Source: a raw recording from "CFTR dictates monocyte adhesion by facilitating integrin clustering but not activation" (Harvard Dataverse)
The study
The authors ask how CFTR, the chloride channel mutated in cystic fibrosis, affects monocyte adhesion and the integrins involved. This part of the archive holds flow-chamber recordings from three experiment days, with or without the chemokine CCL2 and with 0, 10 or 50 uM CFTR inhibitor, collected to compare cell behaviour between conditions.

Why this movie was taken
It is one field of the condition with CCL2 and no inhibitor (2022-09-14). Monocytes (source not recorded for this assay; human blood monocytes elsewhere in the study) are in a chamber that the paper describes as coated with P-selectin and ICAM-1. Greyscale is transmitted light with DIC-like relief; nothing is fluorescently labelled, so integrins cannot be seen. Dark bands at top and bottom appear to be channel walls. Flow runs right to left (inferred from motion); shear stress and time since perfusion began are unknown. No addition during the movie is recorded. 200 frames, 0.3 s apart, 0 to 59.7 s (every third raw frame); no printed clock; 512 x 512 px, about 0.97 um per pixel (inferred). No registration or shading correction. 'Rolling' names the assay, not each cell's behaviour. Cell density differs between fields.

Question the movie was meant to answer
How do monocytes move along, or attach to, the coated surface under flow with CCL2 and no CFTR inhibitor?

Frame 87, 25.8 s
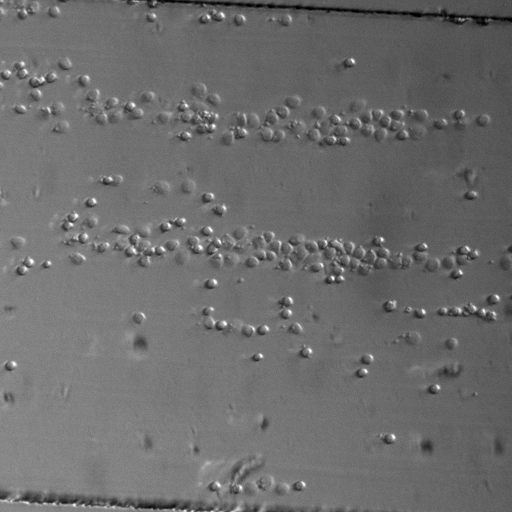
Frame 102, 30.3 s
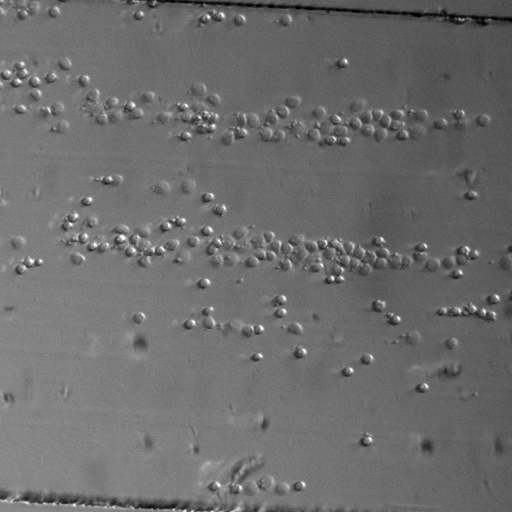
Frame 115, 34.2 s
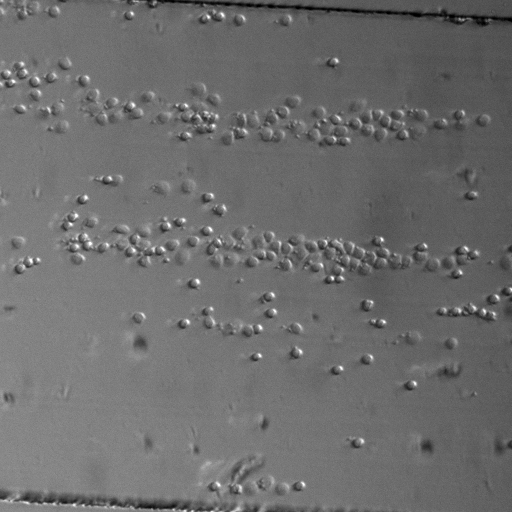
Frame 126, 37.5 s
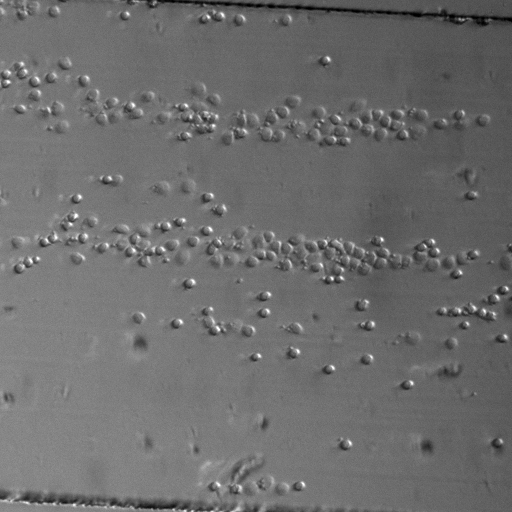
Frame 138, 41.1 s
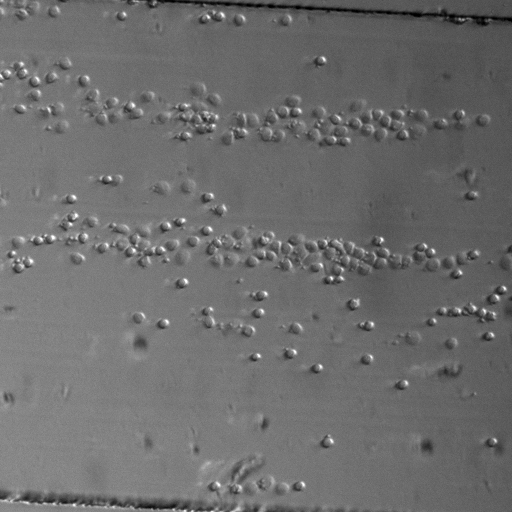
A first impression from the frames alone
Granules stay downstream while the cell translates a large part of a circumference, so these cells may slide or be led by a tether. Seen: in sampled frames the former leader's granule stays on its downstream side from 30.3 to 37.5 s while the cell moves about 25 um, close to one circumference for a cell of about 10 um. The mid-field roller keeps its granule downstream over about 15 um. On the roller near the lower wall the granule lies mostly downstream or on the upper flank, rarely upstream, and I did not see it on the other flank. A body-fixed mark on a rolling cell should pass under and over it. Inference: the cell slides, the granule hangs as a flexible streamer, or it is a forward attachment resembling slings described in rolling neutrophils. This weakens the notes' use of granule swings as proof of rolling.

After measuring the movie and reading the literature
Granule circles a rolling monocyte each circumference
Of three monocytes whose specks seemed to stay in front, one clearly carries its speck around once per cell circumference, one brings it back upstream, and one keeps it in front, so sliding is not shown.

First, what could not be done: the full 10 frames/s recording, a membrane or platelet label, a footprint image and the source paper were unavailable. Height is lost in this projection, so 'over' and 'under' are inferred.

A rolling monocyte turns as it travels, so a speck on its side should swing forward and back once per circumference. The first reader saw specks staying downstream and suspected sliding, a streamer or a forward tether. I followed the named cells in all 200 frames, 0.3 s apart. One of three is clearly cycling, one brings its speck back upstream, and one supports the reader in its window.

The lower-wall cell's granule swings from about 6 px upstream to 8.5 px downstream every 37 px of travel, about four turns (R2 0.72; shuffled maximum 0.47). The cell is about 11.5 px wide, a circumference near 36 px. Raw crops show the upstream visits, and steps under 7 px per frame exclude aliasing. A rolling cell's flank mark stays on its flank, so absence from the other side is expected.

After a skip the mid-field granule is upstream at frames 177-179 and forward again by 190. It also skips about 36 px between frames 168 and 170, so turns cannot be counted.

The ex-clump cell is the counter-case: 26 px in the stated window, about 41 px in all, with no clearly upstream particle. The particle swings nearer and farther and moves with the cell, so it is not anchored. A neighbour that could equally be the 'leader' recurs at 36 px.

The downstream impression has a cause: the lower-wall granule is downstream in 68% of frames, upstream in 22%. It reaches past the cell edge and moves forward faster than back. I infer a flexible, flow-bent attachment on a rolling cell; its identity is untested.

Across four movies, 40 of 126 tracks recur once per turn above their own shuffles, against 16 at half a turn and 4 at one and a half. The excess is clear in NA field 2 and this movie, not in the other two.

PMC5349612 already showed spots repeating each turn and patchy adhesion in HL-60 cells; PMC4928115 showed slings turning with neutrophils. What may remain is the cell type: in NA field 2, rolling speed repeats per circumference in 57 of 79 cells, without a shared pulse. Two of three CCL2 movies do not establish it. The cause is untested.

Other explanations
Pure sliding: excluded in the lower-wall roller (1 cell, about 3%); unlikely in the mid-field cell (10%); about 20% in the ex-clump cell, where rotation is not shown.

Forward streamer or sling that turns with the cell: compatible with rotation and with the forward/back asymmetry. About 40% as a component; it adds to rolling and does not replace it. Sling, platelet or debris cannot be told apart without labels.

Surface-anchored forward tether: an anchored particle would be fixed in the laboratory. The ex-clump particle moves from x 392 to 363 in f102-122. About 5%.

Sampling: upstream phases are shorter in time (22% of frames), and the mid-field return follows a fast skip. About 90% as a contributor.

Tracking, DIC or averaging artefact: swings are visible in raw crops. About 2% for the lower-wall roller.

Aliasing from keeping every third frame: the lower-wall roller's largest step was under 7 px per frame, far below a circumference, so excluded there. The mid-field cell skips about 36 px at frames 168-170, so its turns are not counted.

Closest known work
Nearest: PMC5349612 (opened). HL-60 cells on P-selectin; intracellular spots repeat each rolling cycle, and dwell time recurs at multiples of one turn because adhesion is patchy (30 cells; 51 of 63 footprints periodic). Same: marks repeat per turn, uneven speed. Differs: dark-field, HL-60; their translation-only control lost the periodicity. Left as new here: at most the cell type and coating.

PMC4928115 (opened): mouse neutrophils; slings float downstream and reach the wall only as the cell rotates; tether breaks give micro-jumps; grape-like structures on some tethers. Same: forward appendage turning with the cell. Differs: fluorescent side view, 10 dyn/cm2, neutrophils.

PMC8230032 (opened): review; slings swing from rear to front.

PMC8280113 (opened): tethers and slings on leukemic cells.

PMC3656870 (not opened; abstract): THP-1 membrane tethers on VCAM-1.

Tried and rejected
Measurements against my reading: the ex-clump cell passes about 41 px without an upstream granule. Forward crossings in the lower-wall roller are spaced about 40 and 34 px, not exactly 37. 86 of 126 tracks show no significant image recurrence. Half-turn control windows exceed the null in 16 of 126 (about 6 expected), so that null is somewhat liberal. CCL2 field 2 has no population hump and its significant lags are short, median 27 px. NA_2 track 25 failed its null. The hump was larger in low-residual cells.

Discarded: the first granule detector locked on the bright crescent. The mid-field automatic fit was clipped by its mask, so raw crops were used. A faint blob about 14 px ahead of the mid-field cell (contrast 11; 95th percentile of other cells 10.7) is not claimed. CCL2_1 track 6's sawtooth sits at the crop edge near track 5. The second-cell fits at frames 89-92 caught a neighbour.

